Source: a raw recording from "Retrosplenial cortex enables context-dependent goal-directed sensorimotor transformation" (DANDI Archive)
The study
Thirsty head-fixed mice can earn water by licking within 1 s of a 3 ms whisker deflection, but only during one of two background noises, which alternate every 20 trials. Licking after a 10 ms tone is always rewarded. The authors ask how context changes cortical activity flow from sensation to movement.

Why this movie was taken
It is one of many sessions, not chosen for its content. Awake left dorsal cortex is imaged by widefield fluorescence through cleared skull; single cells are not resolved. GCaMP6f (layer 2/3 excitatory neurons; line inferred) brightens with population calcium. The single dF/F panel runs from -1.2% (black) to +6.0% (white) after subtracting each pixel's 25th percentile, so it shows change, not anatomy. Anterior is right, lateral up, midline at bottom; the top right corner is outside the brain. Frames average 15 raw frames (0.15 s), blurring fast order; smoothing 0.8 px. Pixels 27.8 µm, enlarged 2x. Blood volume, motion and bleaching are uncorrected here. Brown noise (whisker unrewarded): whisker at 2.9 s, no lick response; tones at 11.8 and 20.5 s, first licks about 12.3 and 21.1 s, with water. Other movements are not listed.

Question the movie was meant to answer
Does cortical fluorescence change around the unrewarded whisker stimulus and the rewarded tones, where, and when relative to licking?

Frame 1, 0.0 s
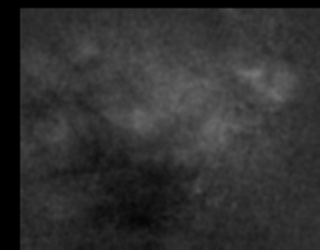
Layer 2/3 excitatory neurons across the left dorsal cortex are in ongoing, patchy activity before any stimulus, as expected of an awake mouse. GCaMP6f brightens as calcium enters spiking neurons, so each pixel pools many cells and their processes, with uncorrected blood volume mixed in.

In mice generally, a whisker deflection reaches barrel cortex through the brainstem and thalamus, lights up primary and secondary whisker somatosensory cortex as two foci (PMC8285666), and can then spread to whisker motor cortex. Tones reach auditory cortex, near the lateral edge of this view, while frontal and tongue-jaw motor areas help plan and drive licking. Here brown noise signals that whisker-triggered licks earn nothing, whereas tones still pay. The test is whether the whisker response stays local while the tones, with their licks and water, recruit cortex broadly.

At this moment, 2.9 s before the whisker stimulus, activity is modest and uneven. Calcium is slightly raised across central-lateral cortex, probably including somatosensory and tongue-jaw areas. A jagged bright patch at the anterolateral rim lies well lateral to tongue-jaw motor cortex and anterolateral motor cortex (ALM), and recurs with the same outline in another session of this mouse, so it probably reflects tissue position rather than frontal firing. Posteromedial cortex near the midline, probably retrosplenial and neighbouring areas, sits near or below its own baseline. Spontaneous whisking, posture shifts or arousal could produce the central pattern, as could slow blood-volume changes; one frame cannot separate them.

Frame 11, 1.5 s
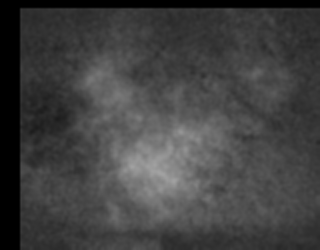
Cortex swings from a lull into a spontaneous burst of activity, still 1.4 s before the whisker stimulus. First, layer 2/3 populations in posterior and central-lateral cortex fall quiet together: calcium drops well below baseline within about 0.3 s and stays low until about 0.8 s, while more anterior cortex keeps a modest signal. Posterior cortex then recovers, a focus ignites in medial cortex at about 1.2 s, and by 1.5 s activity spans much of central-medial cortex, with a second patch posterolaterally, probably in or near barrel cortex.

The medial region that was low at the start is now among the most active, so that dip was a passing state. Changes this fast fit synchronized spiking and GCaMP6f decay better than slow blood-volume drift, although motion could contribute. Unrecorded whisking or limb movement, arousal, or an internally generated wave could drive the burst. Any whisker response must therefore be judged against large spontaneous swings.

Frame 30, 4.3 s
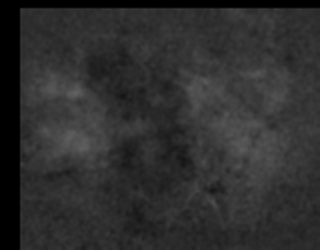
Strong activity follows the whisker deflection at 2.9 s, but much of it is probably not touch. The earlier burst had subsided by 2.4 s. The new rise begins in the 2.85 s frame, whose 0.15 s spans the stimulus, and is already spread over limb and midline cortex as well as barrel cortex. By 3.15 s two layer 2/3 foci stand out, probably medial barrel cortex and forelimb sensorimotor cortex, and they peak near 5.7% and 4.7% at 3.3 s. Secondary somatosensory cortex rises by only about 1.3%.

In another session of this mouse, an unrewarded deflection without a lick evoked a brief response at barrel and secondary somatosensory cortex, peaking within 0.3 s with no limb focus. The main focus here lies about half a millimetre anteromedial to that barrel site. Touch therefore probably adds to a body movement or spontaneous event that started at almost the same moment. Sharper midline edges at 2.85–3.0 s also hint at motion. Tongue-jaw and whisker motor cortex rise by less than 1%, in keeping with no lick.

Activity collapses by 3.9 s, and central cortex sits at or just below baseline at 4.3 s, through reduced firing, increased blood absorption, or both. One trial cannot show a context effect.

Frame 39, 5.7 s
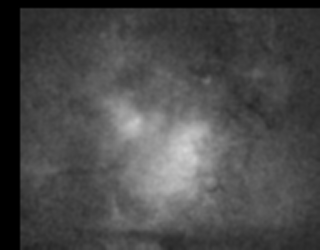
Cortex produces another strong burst without any listed stimulus, 2.8 s after the whisker deflection and with no lick. The central lull lasts through 4.5 s. Layer 2/3 calcium then rises at 4.8 s in orofacial and neighbouring limb sensorimotor cortex, alongside a weaker patch in posterior, probably visual, cortex. By 5.1 s the strongest site, about 2.5%, is at the atlas position of tongue-jaw motor cortex, so licking areas can be active without a registered lick; chewing, grooming or face movement could drive them. By 5.4 s this has waned and activity has shifted medially into limb and trunk cortex. Within about 0.3 s, activity surges there and in a separate posterior-central focus, probably in or near barrel cortex.

The late surge is too abrupt for blood-volume drift alone. Whisking or body movement could engage these areas together through motor commands and sensory feedback. Altered vessel edges at 5.7 s hint at movement, but may exaggerate the brightening.

The forelimb and barrel foci occupy the same places as the pair that followed the whisker deflection, and are nearly as bright (about 4.5% and 4.0%). Such unprompted co-activation makes that earlier response harder to attribute to touch.

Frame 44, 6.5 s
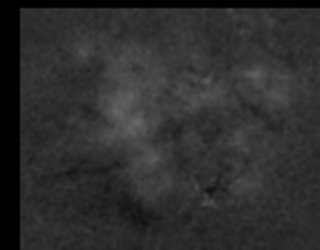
The burst passes from limb and trunk sensorimotor cortex to probable barrel cortex, then dies out. As central-medial calcium begins to fall at 5.8 s, layer 2/3 cells in the posterior-central focus become more active, and two smaller patches lateral to it light up, at the positions of secondary somatosensory and auditory cortex. The posterior focus stays near its peak to about 6.0 s, is still strong at 6.2 s, and is mostly gone by 6.5 s.

The medial area dims while its neighbour brightens, so a uniform brightness artifact cannot explain the sequence. A body movement followed by whisking, with touch and movement feedback reaching barrel cortex later, could produce it; so could a spontaneous wave spreading through cortical connections. The decay over a few hundred milliseconds fits reduced spiking plus GCaMP6f calcium clearance. Posteromedial cortex ends below baseline, where delayed blood absorption may add to quieter firing. Tongue-jaw motor cortex and ALM fall from about 1.3% to 0.3% as the burst moves back, and no lick is listed.

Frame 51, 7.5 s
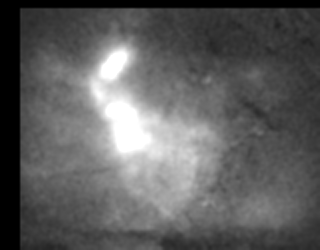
Cortex falls quiet, then produces its strongest burst so far, without a listed stimulus or lick. Layer 2/3 calcium sinks from 6.6 to 6.9 s, most deeply in posterior cortex. By 7.2 s a weak rise, below 2%, spans probable barrel cortex and limb and trunk sensorimotor cortex together. At 7.4 s probable barrel cortex and a separate lateral strip pull ahead, and by 7.5 s both exceed +6%, so the display hides their true peaks.

A surge this large within about 0.15 s points to highly synchronized spiking rather than blood flow. The lateral strip lies at the atlas position of secondary somatosensory cortex, and auditory cortex rises only about 1%, so barrel and secondary somatosensory cortex may be driving each other. Whisking or touch could start this. So could an internally generated discharge: some GCaMP6 mouse lines produce abnormally large, brief events (PMC5604087), although this mouse's line is only inferred.

Tongue-jaw motor cortex and ALM rise by less than 1%, so the burst largely spares licking areas. The activity after the whisker deflection came close in peak brightness, about 5.7%, but covered less than half the area above 2%.

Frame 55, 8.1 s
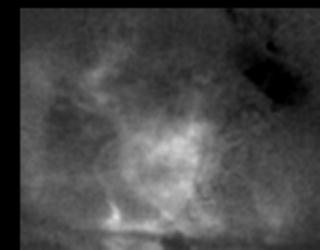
The burst sweeps out of probable barrel cortex into limb and trunk sensorimotor cortex, then burns out with still no listed stimulus or lick. By 7.7 s the layer 2/3 populations form one continuous band above +6%, and posterior cortex briefly reaches about 4%. At 7.8 s the lateral strip is fading while central-medial cortex stays saturated, so peak activity has moved rather than simply dimmed. By 8.1 s a central-medial signal of about 4% remains, plus a narrow focus beside the posterior midline.

The strong discharge thus ran lateral to medial. Spread through cortical connections fits, but so does whisking followed by limb movement.

From 7.7 s a sharp-edged zone at the anterolateral rim sinks below -1.2% while the midline focus brightens. A GFP control mouse, which cannot report calcium, shows the same pairing around its tone and licks, so brain motion probably explains both. The rim zone lies lateral to tongue-jaw motor cortex and ALM, which instead rise to about 2%. Because the pairing appears about 0.3 s after barrel cortex took off, the movement may follow the discharge rather than cause it.

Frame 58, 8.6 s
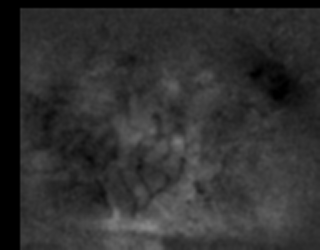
The burst ends, and the blood supply of the cortex that fired probably begins to respond. From 8.1 to 8.4 s, layer 2/3 calcium falls steeply in limb and trunk sensorimotor cortex, as expected when spiking drops and GCaMP6f calcium clears, leaving small weak patches by 8.6 s. Between them a branching vessel pattern darkens, faint at 8.4 s and clear at 8.6 s, about 1 s after the burst's peak. In awake mice generally, active neurons and astrocytes make arterioles dilate on this timescale, and the added hemoglobin absorbs light. Lines that darken without paired bright edges fit this better than displacement, so the posterior dip may be partly vascular too.

The anterolateral rim stays below -1.2% until 8.4 s, then partly recovers by 8.6 s, while the narrow midline focus dims sharply. Their joint change, and the deficit's sharp borders, fit tissue moving back into place, so neither reports frontal or retrosplenial firing with confidence. Tongue-jaw motor cortex and ALM, farther from that rim, simply settle toward baseline.

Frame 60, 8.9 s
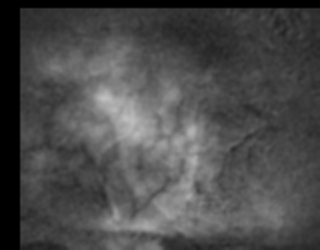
Cortex re-ignites about 0.3 s after the last burst faded, again with no listed stimulus or lick. By 8.7 s, layer 2/3 calcium rises together in a posterior-central focus, probably barrel cortex, the central zone beside it, and a small cluster nearer the front, probably forelimb sensorimotor cortex. By 8.9 s the first two have merged into a bright band, and a posterolateral patch has joined, possibly auditory or association cortex. The near-simultaneous onset suggests a shared drive, such as whisking with body movement or arousal, though a spontaneous event remains possible. At about 4% the band is still below the display ceiling and still climbing at 8.9 s, so the size of this burst is not yet known.

The main medial vessel stays dark, as lasting dilation would predict. The anterolateral rim deficit is mostly gone by 8.7 s, and a sharp vessel edge then appears in anterior cortex, consistent with tissue motion; the rim's recovery says nothing about frontal firing.

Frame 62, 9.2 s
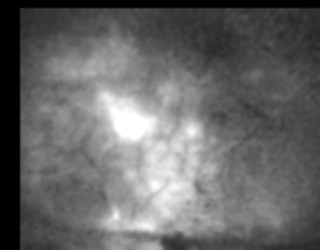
Probable barrel cortex turns the renewed activity into a second very large burst, and limb and trunk sensorimotor cortex follows, again with no listed stimulus or lick. By 9.0 s, layer 2/3 calcium has climbed mainly along the barrel-cortex band, to about 5.5%. By 9.2 s the band's anteromedial part exceeds +6%. Central-medial cortex makes its main jump only between 9.0 and 9.2 s, when hindlimb and trunk cortex goes from under 3% to about 5%, while the posterolateral patch barely changes. This unequal growth suggests local recurrent excitation on top of any shared drive.

The lateral-to-medial order repeats that of the previous burst, which fits spread through cortical connections, or whisking followed by limb movement. Abnormal synchronized discharge also remains possible.

The main medial vessel loses contrast as fluorescence rises around it, which does not show that it has constricted. The anterior vessel edge fades too, perhaps as motion eases. A strip beside the posterior midline also brightens, this time without dimming at the anterolateral rim, so retrosplenial activity is possible. Tongue-jaw motor cortex and ALM reach only about 1.5%.

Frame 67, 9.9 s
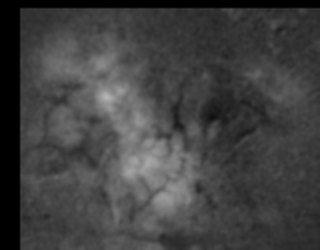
Probable barrel cortex falls first from the burst's peak, but it does not shut down: the burst lingers there and in secondary somatosensory, limb and trunk cortex together. Barrel-cortex calcium drops below the display ceiling soon after 9.3 s, to about 4.4% at 9.4 s, then holds there until 9.6 s while secondary somatosensory cortex stays near 3%. Hindlimb and trunk populations remain near 5% until 9.6 s, and all of these areas fade together by 9.9 s. The lateral-to-medial order thus shapes the onset more than the end. A plateau of several hundred milliseconds suggests continued firing, from recurrent excitation or whisker, limb and trunk feedback, rather than GCaMP6f decay alone. Posterior midline tissue dims too sharply by 9.3 s for calcium clearance alone, so motion probably contributes.

Branching vessels darken through the active zone and posterior cortex at 9.8–9.9 s, roughly 0.7 s after the burst's peak. As after the first burst, this fits dilation adding hemoglobin, although falling tissue fluorescence and paired bright-dark edges in anterior cortex mean motion may sharpen them. Tongue-jaw sensory and motor cortex, just ahead of the active zone, dims from 9.4 s, through reduced firing, blood absorption or both. No lick or stimulus is listed.

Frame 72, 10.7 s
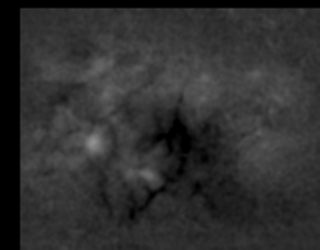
The cortex that burst now fades while its blood supply probably takes over the signal. From 9.9 to 10.5 s, layer 2/3 calcium declines through limb and trunk sensorimotor cortex, leaving a small remnant. The medial vessel branches darken steadily, and a vessel-centred deficit just anterolateral to the remnant reaches the -1.2% floor from 10.1 s. The deficit broadens to about 10.5 s, 1.2 s after the burst's peak, as arteriole dilation would predict. The anterior bright-dark edges largely fade by 10.7 s while the vessels stay dark, so motion is a weaker explanation for the vessel darkening than the last note allowed. The haze between branches could combine added tissue blood with reduced firing.

Posterior cortex does not simply decay: a patch brightens to 10.2 s, then narrows to a compact focus that strengthens by 10.7 s, perhaps posterior parietal or higher visual neurons firing locally. Lateral frontal cortex also recovers from its dip. The tone is still 1.1 s away.

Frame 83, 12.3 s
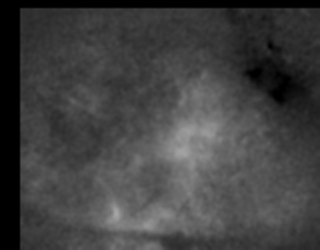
The rewarded tone at 11.8 s is followed by a broad cortical rise that starts before the first lick and includes tongue-jaw cortex by the time licking begins. Beforehand, at 10.8 s, a focus between auditory and secondary somatosensory cortex lights up together with hindlimb or trunk cortex. The posterior focus then fades by 11.3 s, and posterior and central cortex sinks into a diffuse low by 11.7 s while vessel contrast eases, as expected when dilation wanes. In the first frame after the tone, auditory cortex rises about 0.6%, as a sound response would. By 12.0 s, layer 2/3 calcium is up across central, medial and anteromedial cortex, about 0.3 s before the lick, suggesting lick preparation, early body movement or arousal. A posterior oval, probably visual cortex, stays low until after 12.0 s, but its low began before the tone.

At 12.3 s, as licking begins, limb cortex reaches about 3% and tongue-jaw sensory and motor cortex just under 2%. The anterolateral rim starts to dim by 12.0 s and a posterior midline focus follows, so brain motion begins before the lick. A GFP control mouse also brightens broadly after its tone and before its lick, so movement and blood may supply part of this rise. The smooth central focus, without vessel outlines, fits calcium better.

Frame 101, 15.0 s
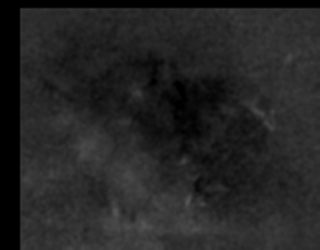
Cortex holds a broad, active state through early licking and water, then quiets in stages, with tongue-jaw cortex leaving first. Tongue-jaw sensory and motor cortex peaks near 1.8% around 12.3–12.5 s and is at or below baseline by 13.2 s. At 12.8 s calcium is still high in central-medial sensorimotor cortex and rising posteriorly. By 13.2 s the sensorimotor peak has faded while posterior cortex, including the earlier low oval, stays raised to 13.7 s. Tongue and body feedback, reward and arousal could sustain this; the rewarded movement cannot be separated from the tone.

The posterior midline focus and anterolateral rim deficit strengthen at 12.8 s, weaken at 13.2 s, return at 13.7 s and largely disappear by 14.6 s. This shared rise and fall fits brain motion, perhaps during licking.

By 14.1 s a dark band spans lateral-central and anterior cortex, including tongue-jaw cortex at about -1%. A GFP control mouse develops a similar low, with dark vessels, 1–2 s after its own tone and lick movement, so delayed blood absorption probably accounts for much of it. Posterior-central cortex, probably including barrel cortex, and limb cortex briefly re-activate at 14.6–14.7 s, then fall quiet by 15.0 s, leaving central cortex near the floor.

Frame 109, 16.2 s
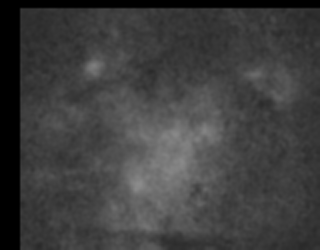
Cortex stays quiet for about 0.8 s, then switches back on without a listed stimulus or lick. The low migrates from anterior and lateral-central toward posterior-central cortex by 15.8 s while anterior tissue recovers. That slow shift fits regional differences in firing plus clearing blood volume.

At 15.8 s two compact, widely separated layer 2/3 populations activate together, one posterolateral, between the auditory and secondary somatosensory positions, and one posteromedial, probably in hindlimb or trunk cortex or adjoining parietal cortex. A similar pair lit up at 10.8 s, so shared input or direct connections probably couple them. By 16.1 s calcium rises across central-medial sensorimotor cortex, too abruptly for hemoglobin clearance alone. At 16.2 s both foci fade as the central zone strengthens, so activity shifts rather than scales uniformly. Movement onset, arousal or a spontaneous wave could drive this.

Tongue-jaw sensory and motor cortex rises by about 1% with the central zone. The bright patch at the anterolateral rim reappears at 16.2 s beyond these areas, and a sharp dark midline strip appears from 16.1 s, so brain motion contributes.

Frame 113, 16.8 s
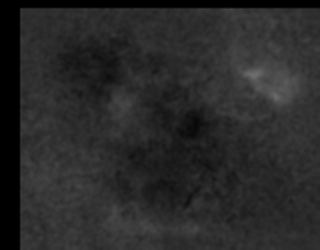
The spontaneous activation collapses within about 0.5 s, and the cortex that had been active drops into a low state. Layer 2/3 calcium in central-medial sensorimotor cortex fades from 16.2 s, leaving a small remnant at 16.5 s, and is gone by 16.6 s. The decline fits reduced spiking plus GCaMP6f calcium clearance, perhaps aided by inhibition. A posterolateral patch stays weakly active to 16.5 s, and a compact population at the barrel-cortex position is briefly distinct at 16.6 s, so shutdown is not simultaneous everywhere.

A round central deficit emerges at 16.5 s and deepens to 16.8 s while one short medial vessel segment darkens slightly. This timing could mark early arteriole dilation, with added blood absorption on top of quieter firing, but the branching vessel pattern that followed the largest bursts is absent. Posterolateral cortex, where a focus had been active, also sinks by 16.8 s.

The bright patch at the anterolateral rim strengthens to about 16.5 s and persists, even as the dark midline strip fades. Tongue-jaw motor cortex and ALM meanwhile fall to baseline, so the patch does not report sustained frontal activity; a small lasting shift of the tissue is likelier.

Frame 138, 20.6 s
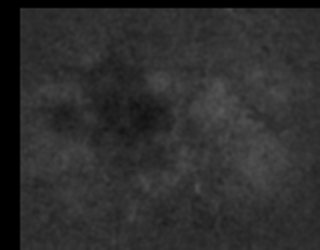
Cortex falls deeper into its quiet state, partly recovers, then fires one more unprompted burst before the second tone. At 17.4 s a band from posterolateral through central to medial cortex sits low, about 1.2 s after the last activation, as reduced firing plus delayed blood absorption would predict. Its recovery by 18.0 s is quick for hemoglobin clearance alone, so renewed layer 2/3 firing probably contributes. A lateral-central focus is weakly active at 18.6 s, probably in orofacial somatosensory cortex, while the secondary whisker area farther back is below baseline. By 19.4 s limb sensorimotor cortex is moderately active, peaking near 2.8%, with tongue-jaw cortex at about 1% and no listed stimulus or lick. By 20.0 s the limb activity has mostly faded.

The anterolateral rim patch keeps its jagged shape for about 2 s and brightens at 18.0 s alongside sharp vessel edges, which fits a sustained brain shift.

At 20.6 s, at tone onset, posterior-central cortex is low and anterior-central cortex modestly raised, much as at 20.0 s. No tone response is evident yet, and licking is still 0.5 s away.

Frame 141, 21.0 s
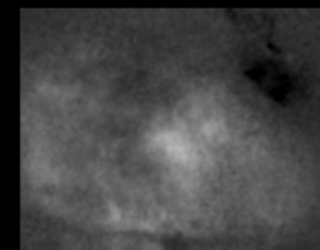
The second rewarded tone is followed by a broad cortical rise that, as after the first tone, begins before the first lick at about 21.1 s. By 20.7 s auditory cortex rises about 0.8%, probably responding to the tone, while layer 2/3 calcium rises in central cortex and in ALM. By 20.9 s the posterolateral patch has blurred into wider posterior activity, and two neighbouring central foci surge: one in forelimb sensorimotor cortex, the other in tongue-jaw sensorimotor cortex. At 21.0 s they reach about 3.7% and 3.0%, so tongue-jaw cortex is already engaged just before the registered lick. Barrel and secondary somatosensory cortex stay below 1%, so recruitment is uneven.

This rise could reflect lick preparation, early jaw or body movement, or arousal. Its repetition after both tones makes a chance spontaneous burst less likely.

The anterolateral rim dims at 20.7 s and drops near the floor by 20.9 s, as a posterior midline focus and sharp midline edges appear. Brain motion therefore probably starts before the registered lick, perhaps with jaw opening or postural bracing. A GFP control mouse brightens at a similar delay after its tone, so movement and blood may inflate the broad part of this rise, while the foci fit calcium better.

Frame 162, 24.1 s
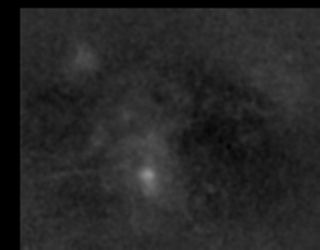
Licking brings tongue-jaw cortex to its peak, and cortex then repeats the staged sequence seen after the first tone. At 21.2–21.3 s, right at the first lick, tongue-jaw sensory and motor cortex reaches about 3.5–4.6% and overtakes limb cortex, as tongue movement and its feedback would predict. It falls to about 1% by 21.6 s and below baseline by 22.0 s, while posterior cortex stays raised to 22.1 s. By 22.5 s a low at the display floor covers tongue-jaw and neighbouring anterior cortex, about 1.3 s after that peak. Arteriole dilation adding hemoglobin fits, since a GFP control shows a similar late low, with reduced layer 2/3 firing possibly adding to it.

The posterior midline focus and bright vessel edges persist from 21.6 to about 23.3 s, then disappear by 23.7 s together with the anterolateral rim deficit. A sustained postural shift or continued licking could explain this.

From 23.3 s a burst builds in limb and trunk sensorimotor cortex, reaching about 4% at 23.7 s without a listed stimulus, perhaps as the mouse relaxes or moves. By 24.1 s it has mostly collapsed, leaving a compact posteromedial focus and a weak posterolateral patch. These are the places where paired foci lit up earlier, so they may form a separate event. The burst resembles earlier unprompted ones, so it need not encode reward.

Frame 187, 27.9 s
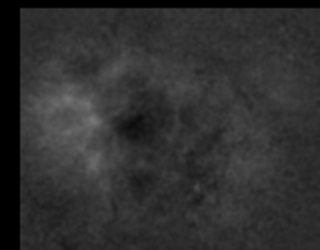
With no stimulus or lick listed, a pair of distant cortical populations fires repeatedly, and cortex otherwise swings between lows and moderate activity. The posterolateral focus, between auditory and secondary somatosensory cortex, and the posteromedial one, probably hindlimb or trunk cortex, are active together at 24.3 s and fade by 24.6 s. They return at 24.9–25.1 s and again at 25.4 s, while most tissue between them stays low. At 25.5 s both reach about 3%, and a strip joins from the medial focus to tongue-jaw cortex. The same pairing occurred at 10.8 and 15.8 s, so direct connections or shared thalamic input probably couple them.

Limb sensorimotor cortex dips near 24.5 s, 0.8 s after the previous burst, and drops to the display floor from 26.4 to 26.7 s, about 0.9 s after the paired event. Delayed arteriole dilation could contribute to both lows, as could quieter firing. By 27.0–27.3 s calcium is moderately raised across this zone, a recovery too fast for hemoglobin clearance alone, which suggests renewed synchronized firing.

By 27.9 s activity has shifted to the posterior oval, probably visual cortex, beside a smaller central low. Arousal, movement or spontaneous activity could drive this shift.

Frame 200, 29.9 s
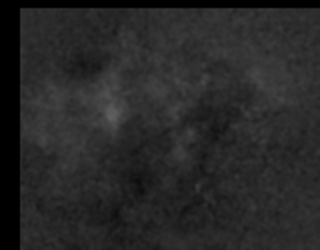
Two waves of activity cross sensorimotor cortex about 0.9 s apart, with no listed stimulus or lick. From 28.05 to 28.2 s a compact posterolateral layer 2/3 population is active, perhaps in auditory or temporal association cortex, while the posterior oval begins to fade. By 28.4 s the central low has filled in too quickly for blood clearance alone, starting in probable barrel cortex. By 28.5 s a band runs from secondary somatosensory cortex through probable barrel cortex to a peak of nearly 3% in limb cortex, while lateral-central cortex stays low. The band separates into two foci at 28.8 s and is weak by 29.2 s.

A weaker band with a similar layout returns at 29.4–29.6 s, suggesting that shared connections or repeated whisking and body movement recruit these areas together. By 29.9 s only a small focus, probably barrel cortex, remains.

Tongue-jaw motor cortex and ALM rise to about 1% only at 28.4 s, when posterior midline tissue also brightens briefly, so licking areas are barely involved and motion may contribute. The patch at the anterolateral rim lies beyond them and does not report frontal motor activity. An anterior-central low at 29.6–29.9 s could combine quieter firing with delayed dilation.

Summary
Layer 2/3 excitatory populations in this awake cortex alternate between synchronized bursts and quiet states, and sensory and licking events add to that rhythm. Without any stimulus, central-medial sensorimotor cortex burst at 1.5 and 5.7 s. Two larger bursts peaked around 7.5–7.7 and 9.2 s, beginning in probable barrel cortex and spreading to limb and trunk sensorimotor cortex. The whisker deflection at 2.9 s was followed by strong foci in probable barrel and forelimb cortex, up to about 5.7% at 3.3 s. Both tones were followed by a small auditory rise, then broad activity (from 12.0 and 20.7 s) that included tongue-jaw cortex, peaking at 12.3–12.5 s and, more strongly, at 21.2–21.3 s around the licks. Posterior cortex stayed raised through licking and water, then a low followed (14.1 and 22.5 s). Vessels darkened after the large bursts (8.6, 9.9 s), probably as dilation added light-absorbing hemoglobin. Weaker waves and paired foci continued to 29.9 s. The jagged anterolateral patch lies at the brain's rim, lateral to tongue-jaw motor cortex and ALM, and mainly tracks brain position.

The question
Partly answered. After the whisker stimulus, probable barrel and forelimb cortex rose together, starting in the frame that contains the stimulus, with no lick. The same two foci burst unprompted at 5.7 s, and in another session of this mouse whisker responses stayed at barrel and secondary somatosensory cortex, so touch probably explains only part of this event. After each tone, central and anteromedial cortex rose about 0.3–0.4 s before the first lick. Tongue-jaw cortex was active by 20.9 s in the second trial and peaked around both licks. The repetition, and a similar focus after the tone in the other session, make a tone- or movement-linked rise fairly convincing. It does not separate sound, lick preparation, early movement and arousal, and a GFP control mouse also brightened by 1–3% after its tone and before its lick, so part of the broad rise may not be calcium. One whisker trial in one context cannot show a context effect.

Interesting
First, probable barrel cortex led two bursts above +6%, with medial cortex following. This could be recurrent spread, whisking followed by limb movement, or the abnormal discharges known in some GCaMP6 lines (PMC5604087). Signs of brain motion appeared only about 0.3 s after the first of these took off. The order is fairly sure, the cause is not. Face and body video, local field potentials and a different indicator line would test it.

Second, vessels darkened about 0.7–1.2 s after the large bursts, and tongue-jaw cortex went low 1–2 s after its lick-related peaks. This probably shows neurovascular coupling; the GFP control has a similar late low, although motion also sharpens edges. Interleaved 405 nm or hemoglobin-absorption imaging, with motion registration, could separate blood from calcium.

Third, a posterolateral focus between auditory and secondary somatosensory cortex and a posteromedial one in probable hindlimb or trunk cortex lit up together at 10.8, 15.8, 24.3, 25.1 and 25.5 s, with quieter tissue between them. Their local signals were more correlated with each other (r about 0.65) than the posterolateral site was with any other place tested, and the other session of this mouse showed the same pairing (r about 0.48). They may form one network, through direct connections or shared thalamic input. Confidence in the pairing is moderate, in its route low. Correlation maps across mice, tracing, and silencing one site while imaging the other would test this.

